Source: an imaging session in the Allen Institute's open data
# One picture in eight lifts the inhibitory network of a mouse's visual cortex

A mouse watched eight familiar photographs, each flashed over and over. The inhibitory neurons of its primary visual cortex pulsed with the flashes. One picture evoked the latest pulse of all, and one of the weakest. Yet for as long as that picture kept repeating, about four in five of the recorded cells stayed more active, even during the blank gaps between flashes. The lift was about two-thirds as large as the one that came with running, the best-known influence on these cells.

A plausible explanation is that ordinary familiar pictures hold much of the inhibitory network down, and that this one fails to. The evidence for that reading is partial. It comes from one session in one mouse.

## The cells and the experiment

Cortical inhibitory neurons restrain excitatory cells, and they also restrain each other. Other work has sorted them into families. Parvalbumin cells act quickly, near the cell bodies of their targets. Somatostatin cells inhibit dendrites and other interneurons. VIP cells, named for a peptide they make, inhibit somatostatin cells and are inhibited in return. Neurogliaform cells, common near the cortical surface, deliver slow, long-lasting inhibition. A stimulus that excites one family can therefore silence another.

This 20-week-old male carried the calcium indicator jGCaMP8s in inhibitory neurons of all families. The recording does not say which cell belongs to which, so every family assignment below is a guess. Eight planes were imaged about 11 times a second. They lay 36 to 284 µm deep in a column 400 µm wide, covering roughly layers 1 to 3, and yielded 285 distinct cells that stayed in view. Activity is mostly given in SD, the standard deviation of each cell's own signal during the task. Cell counts refer to statistically reliable effects.

For an hour, a picture appeared for a quarter of a second every three-quarters of a second. After a block of repeats, typically lasting 10 seconds, it changed, and a prompt lick earned water. On 192 occasions a flash was left out. Five minutes of grey screen came before and after the task, and a short film, shown ten times, ended the session.

The mouse was at the stage of working with its training pictures, but it worked unevenly. From the 8th to the 26th minute of the task it lapsed, catching only 1 of 106 changes. It was plainly awake, since it ran for 60% of that lapse. In the rest of the hour it caught 78 of 161 changes (48%) and licked at about 10% of comparable repeats.

## One picture raises most of the network

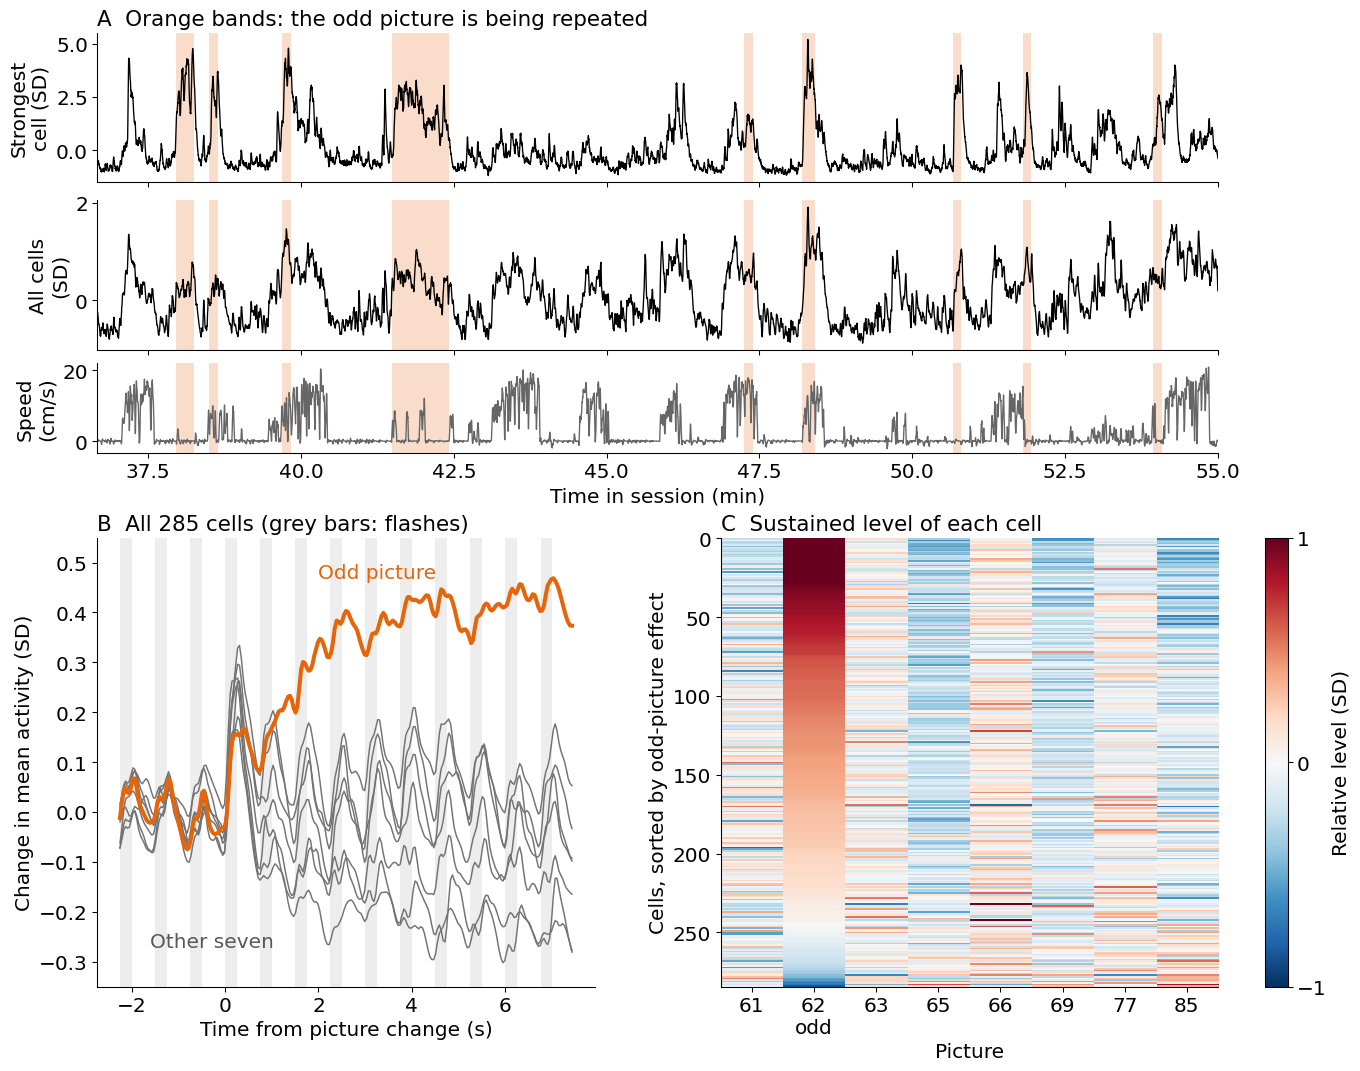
The odd picture, number 62 in the Allen Institute's set, filled 33 of the 272 blocks. From its fifth flash onward, 224 cells (79%) were more active than under the other pictures, and 27 (9%) were less active. For 190 cells it produced the highest sustained level of all eight; no other picture came first for more than 23. The average lift across all cells was 0.49 SD, whereas chance alignments of pictures and activity never gave more than 0.14. The typical cell's fluorescence stood 27% above baseline, against 15% under the other pictures. The lift was largest at 146 µm, where the median was 0.91 SD.

The signal rose halfway in about a second and a half and faded at a similar pace after the next change. Much of this slowness probably belongs to calcium, because estimated firing was near its new level by the second flash. The persistence between flashes seems to be more than lingering calcium. In the last quarter-second of each gap, the raised cells' estimated firing was still about twice its usual value.

Running and licking did not account for the lift. The mouse averaged about 5 cm/s under the odd picture and the others alike, and it licked no more often. The lift appeared in both halves of the task (0.44 and 0.57 SD), during the lapse (0.44), during running (0.33) and at rest (0.62). The surrounding mesh of inhibitory fibres brightened too, but 206 cells still rose with that glow fully subtracted. Pupil and gaze could not be checked, but general arousal is a poor fit: how much a cell gained from running said nothing about how much it gained from the picture (correlation 0.01).

## The lift looks partly like a release from suppression

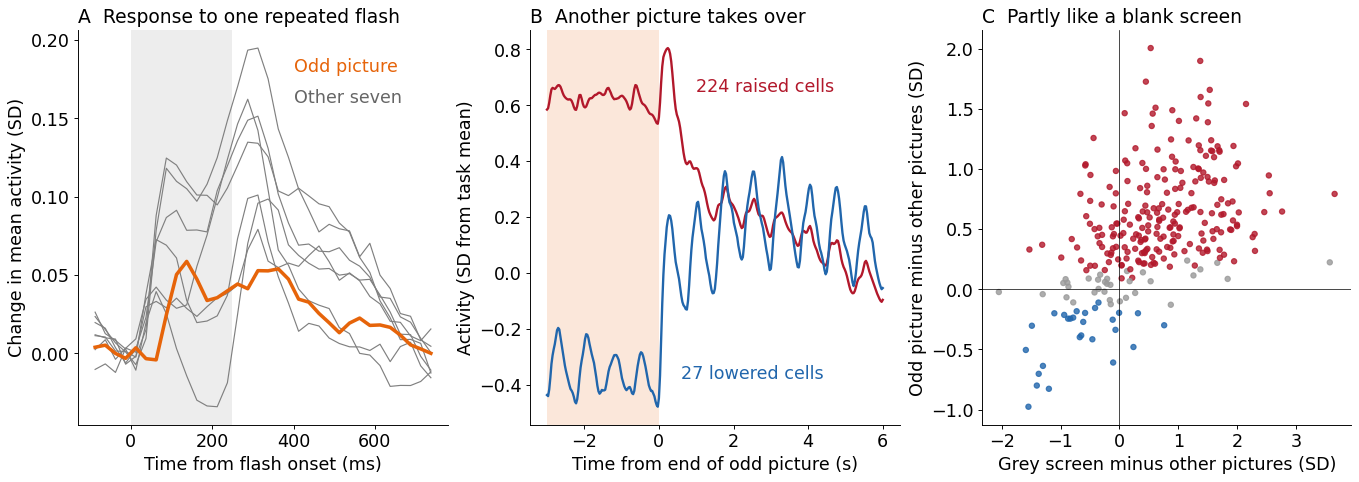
The odd picture was slow to drive this patch of cortex. The population began responding to it after about 80 ms, roughly 40 ms later than to the other seven. The response peaked at 0.06 SD, against 0.08 to 0.20 for the others. It was not alone in being weak, however. The next lowest peak was not reliably higher, and another picture mainly suppressed the population while it was on the screen.

The 27 cells that the odd picture lowered are candidates for a missing brake. Of these, 22 were normally excited by flashes, and 18 lay at 224 µm or deeper. When another picture took over, they jumped on its very first flash. The raised majority gave a brief burst and then sank.

A blank screen acted much like the odd picture. With running matched, the raised cells were 0.77 SD more active on plain grey than under the seven ordinary pictures, and the lowered cells were 0.66 SD less active. Across all cells, the effects of grey and of the odd picture had a rank correlation of 0.52. Averaged over time, the stream of ordinary pictures left the inhibitory population less active than no picture at all, although the grey periods also differed in having no task.

Other work supplies a circuit that could do this. In mouse visual cortex, somatostatin cells prefer high contrast, while VIP cells prefer low contrast and are often suppressed by strong patterns (Millman and colleagues, eLife, 2020). My guess is that the odd picture offers little contrast in the part of the visual field that this patch serves. It would then recruit somatostatin cells poorly and leave their targets free. The pictures were not available to check. If the guess is right, a different patch of cortex should have a different odd picture.

Several results resist this simple account. Three other pictures also gave small flash responses, yet they produced the lowest sustained levels. Among the ordinary seven, larger flash responses actually went with higher levels (correlation 0.88). The lowered and raised cells did not seesaw from block to block once picture and running were allowed for (correlation +0.14). And 56 raised cells were more active under the odd picture than in either grey period, about two-thirds of them reliably so, which hints at some real excitation as well.

Nor does visual stimulation suppress these cells in general. The film, although it came last and so is harder to compare, put the population 1.2 SD above its level under the ordinary pictures. The suppression may depend on repetition or familiarity.

## Running raises the level and strengthens the pulses

Running was the largest measured influence during the task. It raised 235 cells and lowered 26, with an average effect of 0.69 SD. It predicted 19% of the typical cell's fluctuations, against 6% for picture identity. The effect varied strongly with depth. Its median was 0.24 SD just below the surface, 1.28 SD at 224 µm, and about 0.3 SD in the deepest plane.

Running also changed the response to flashes. A repeated flash excited 163 cells and suppressed 69, though the split became about even with the glow of surrounding fibres fully subtracted. The excited cells responded four times as strongly in the running mouse as in the still one (0.20 against 0.05 SD). Across all cells, the net response to a repeat nearly vanished at rest, falling from 0.11 to 0.01 SD. The response to a new picture fell from 0.26 to 0.20, a loss that was not reliably smaller.

At rest, therefore, the summed pulses of the network marked mainly changes, and during running they marked every flash. Individual cells still registered repeats in the resting mouse. About a quarter were excited and over 40% were suppressed, and the two effects cancelled.

Locomotion is known to raise the activity of VIP, somatostatin and parvalbumin cells together during visual stimulation (Pakan and colleagues, eLife, 2016). Neuromodulators and stronger excitatory input are the probable causes. Such a boost could tip the balance of each flash from suppression towards excitation.

## A group near the surface surges regardless of running

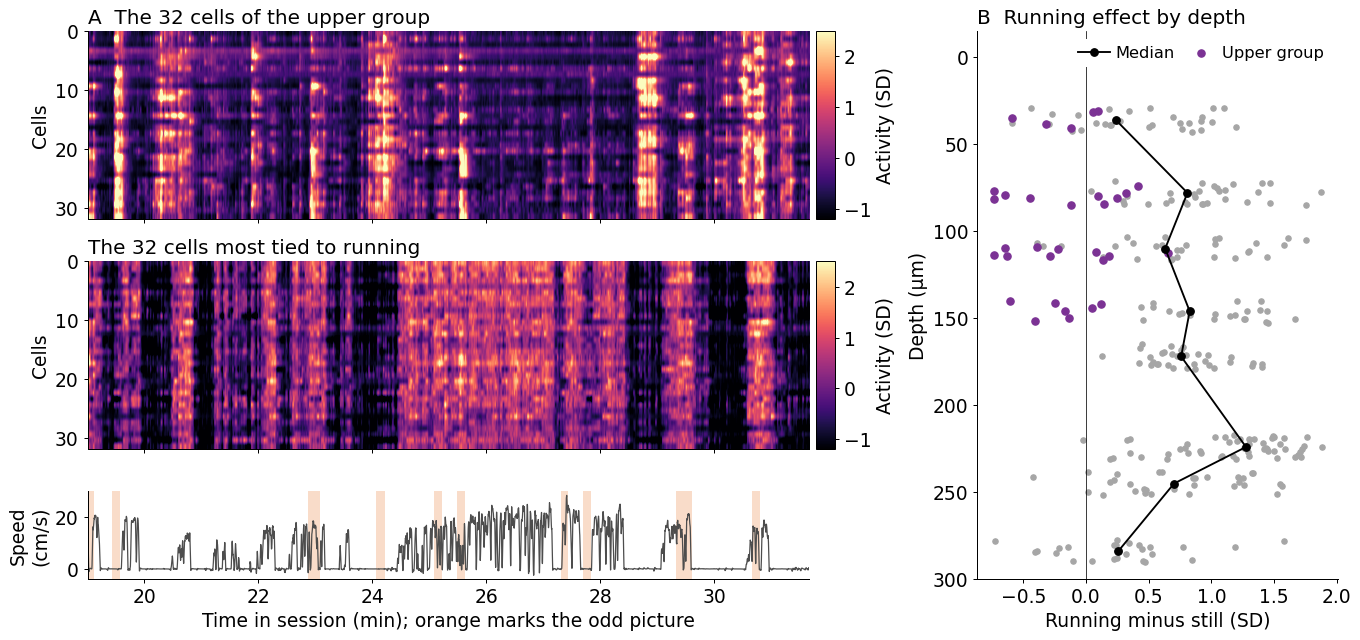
Thirty-two cells formed a group that stood apart from the running rhythm. All lay between 36 and 146 µm, where they made up 22% of the cells; none of the 142 deeper cells joined them. Their joint activity had a correlation of −0.05 with running, against 0.64 for the rest of the population. Individually, 12 were somewhat lowered by running and 7 somewhat raised.

They were tightly bound to one another. A typical pair correlated at 0.61, whereas a member and a non-member at similar depths correlated at 0.28. Distance mattered little, with pairs more than 200 µm apart still reaching 0.58. A nearly identical group, picked from the first half of the task alone, held together just as well in the second half (0.66). Its border is soft, however, and a core of about 17 cells is the most secure.

The group hardly pulsed with repeated flashes. Instead it surged about 50 times in the hour, typically for some 10 seconds, with about four-fifths of its members taking part. The odd picture lifted these cells twice as much as the average cell. It coincided with 21 of the surges, although it occupied only 11% of the task. Still, something else also unites them. They remained correlated with the effects of picture and running removed (0.58, against 0.35 among their neighbours), and on the grey screen (0.45).

The surges had no clear behavioural meaning. The group seemed more active before successful detections and before running bouts, but neither tendency was reliable once the picture and the mouse's movement were taken into account.

Their shallow position makes neurogliaform cells one candidate. One neurogliaform subtype is known to fire more during running and another more during quiet states (Bugeon and colleagues, Nature, 2022). In auditory cortex, related layer 1 cells are tightly controlled by somatostatin cells (Abs and colleagues, Neuron, 2018). If the 27 lowered cells are somatostatin cells, there is a hint of such control here. The group tended to be high when they were low, though only weakly (correlation −0.21 with picture and running allowed for). A VIP subtype that prefers rest, or a shared input tied to an unmeasured state of arousal, would also fit.

## Changes register even when the mouse ignores them

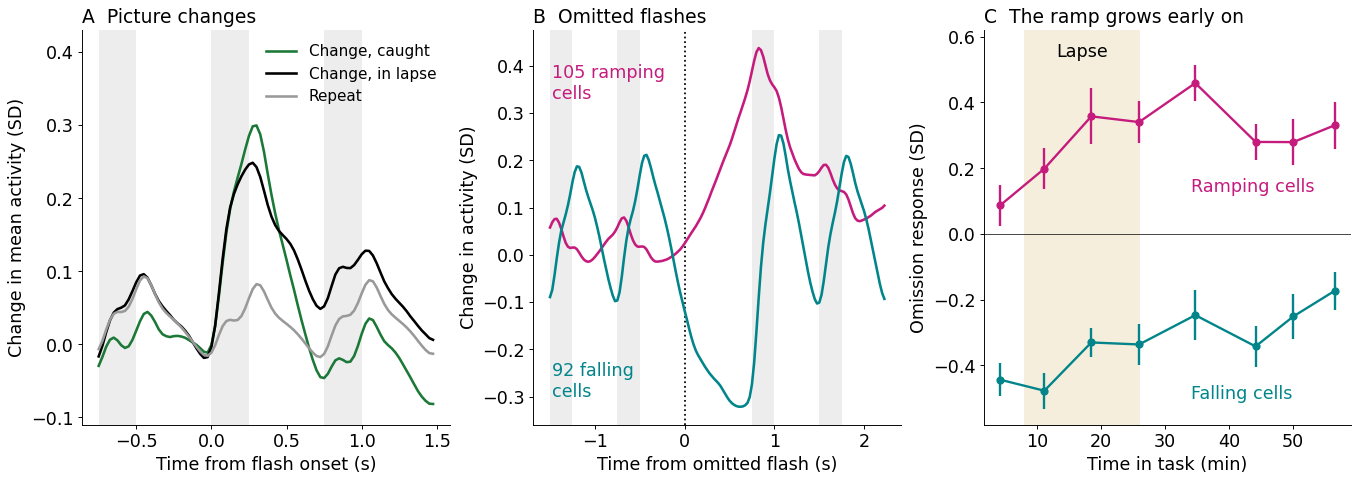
A new picture drew a larger response than a repeat in 241 cells (85%). The population response was four times as large, 0.24 against 0.06 SD, and the advantage was gone by the second flash.

The long lapse shows how little this signal depends on doing the task. The 79 changes that the mouse caught evoked 0.24 SD, and the 105 that it ignored during the lapse evoked 0.22. With pictures and running matched, caught changes led by a marginal 0.05 ± 0.03 SD. News of the change therefore reached these cells even when the mouse did nothing with it. Reward left no consistent mark on the population's average either. One to three seconds after a caught change, some cells were higher and others lower than after a missed one, but the water cannot be separated from the licking and slowing that came with it.

Adaptation of the inputs probably explains part of the change response. After a single omitted flash, the same old picture evoked 0.21 SD across the population, almost as much as a new one. That figure is flattered by the gap itself, during which some cells were already climbing and the calcium in others had drained away. In the flash-driven cells, a little over a second of rest restored only about half of the extra response that a new picture drew.

## The response to a missing flash grows early in the session

When a flash was omitted, 105 cells ramped upward until the next one arrived, and 92 fell. Ramping cells made up 45% of the cells in the upper four planes and 28% in the lower four. Their ramp was about twice as large during running as at rest (0.36 against 0.19 SD). Such ramps are a known feature of VIP cells in mice viewing familiar pictures (Garrett and colleagues, eLife, 2020).

Here the ramp looked more like recovery from suppression than like surprise. It began before the flash was due and continued smoothly through the empty slot, as electrical recordings in this task have also found (Nitzan and Buzsáki, Science Advances, 2025). The cells that ramped most tended to be those most active during minutes of plain grey, when no flash could be expected (rank correlation 0.61). The ramp was small under the odd picture, 0.15 SD against 0.29 overall, as if there were less suppression to recover from. But it was just as small under the picture that held the network lowest, which that account does not predict.

The ramp was nearly absent at first. It averaged 0.09 SD over the first 24 omissions, which spanned eight minutes, and 0.34 SD from the fifteenth minute on. Running and picture identity did not explain the growth. The ramp grew as the mouse stopped working, and it remained when the mouse resumed. The same electrical study also found omission responses growing over a session.

The standard training contains no omissions, so the circuit may have been learning about them, though whether these were the mouse's first is unknown. A plainer explanation is also available. The shift extended beyond the ramping cells: the dip in the falling cells shrank from 0.44 to 0.28 SD, and the remaining cells moved upward by a similar amount. With running matched, the falling cells' response to flashes also weakened by about a fifth. If these flash-driven cells inhibit the others and slowly adapted, their grip would loosen. A simple alarm at a broken expectation should have been strongest for the first omissions, and the ramp did the opposite.

## Preferences hold steady, and almost no cell is indifferent

Fifty-three cells gave no net response to repeated flashes, but 48 of them were lifted by the odd picture, much like the rest. They would look unresponsive if judged by each flash against the moment before it. Only one very dim cell showed no fast response to flashes, picture identity, changes or omissions. The film drove a repeatable pattern in 282 of the 285 cells. Truly silent neurons may have been too dark to find.

Preferences were broad but stable. The 247 cells whose flash responses distinguished the pictures kept similar profiles between the two half-hours (median correlation 0.75). Only 45% kept the same favourite, against 17% by chance. However, alternate blocks drawn from across the hour agreed about as poorly (43%), so the switching reflects near ties and noise more than drift. The population's pattern in the first half, sustained levels included, identified the picture on 97% of repeated flashes in the second, and on 94% even when the mouse was still.

A few cells were sharply selective. Two, at 110 and 245 µm, singled out picture 66 in both halves of the task. The deeper one held its fluorescence 62% above baseline for that picture and no more than 23% for any other. One cell at 284 µm did the reverse, pulsing to every picture except the odd one. It was also the cell most opposed to running. Most interneurons probably pool input from many differently tuned neighbours, and these exceptions may draw on a narrower set.

## What the session adds

These inhibitory cells carried two visual signals. A fast pulse followed each flash, shrank after one presentation and depended little on whether the mouse was working. A sustained level depended on which picture was repeating. For seven pictures the two went together, and the eighth broke the rule. Because excitatory cells were not recorded, the consequence for cortical output is unknown. Within the inhibitory network, a picture that seemed among the least effective flash by flash kept the most cells active.

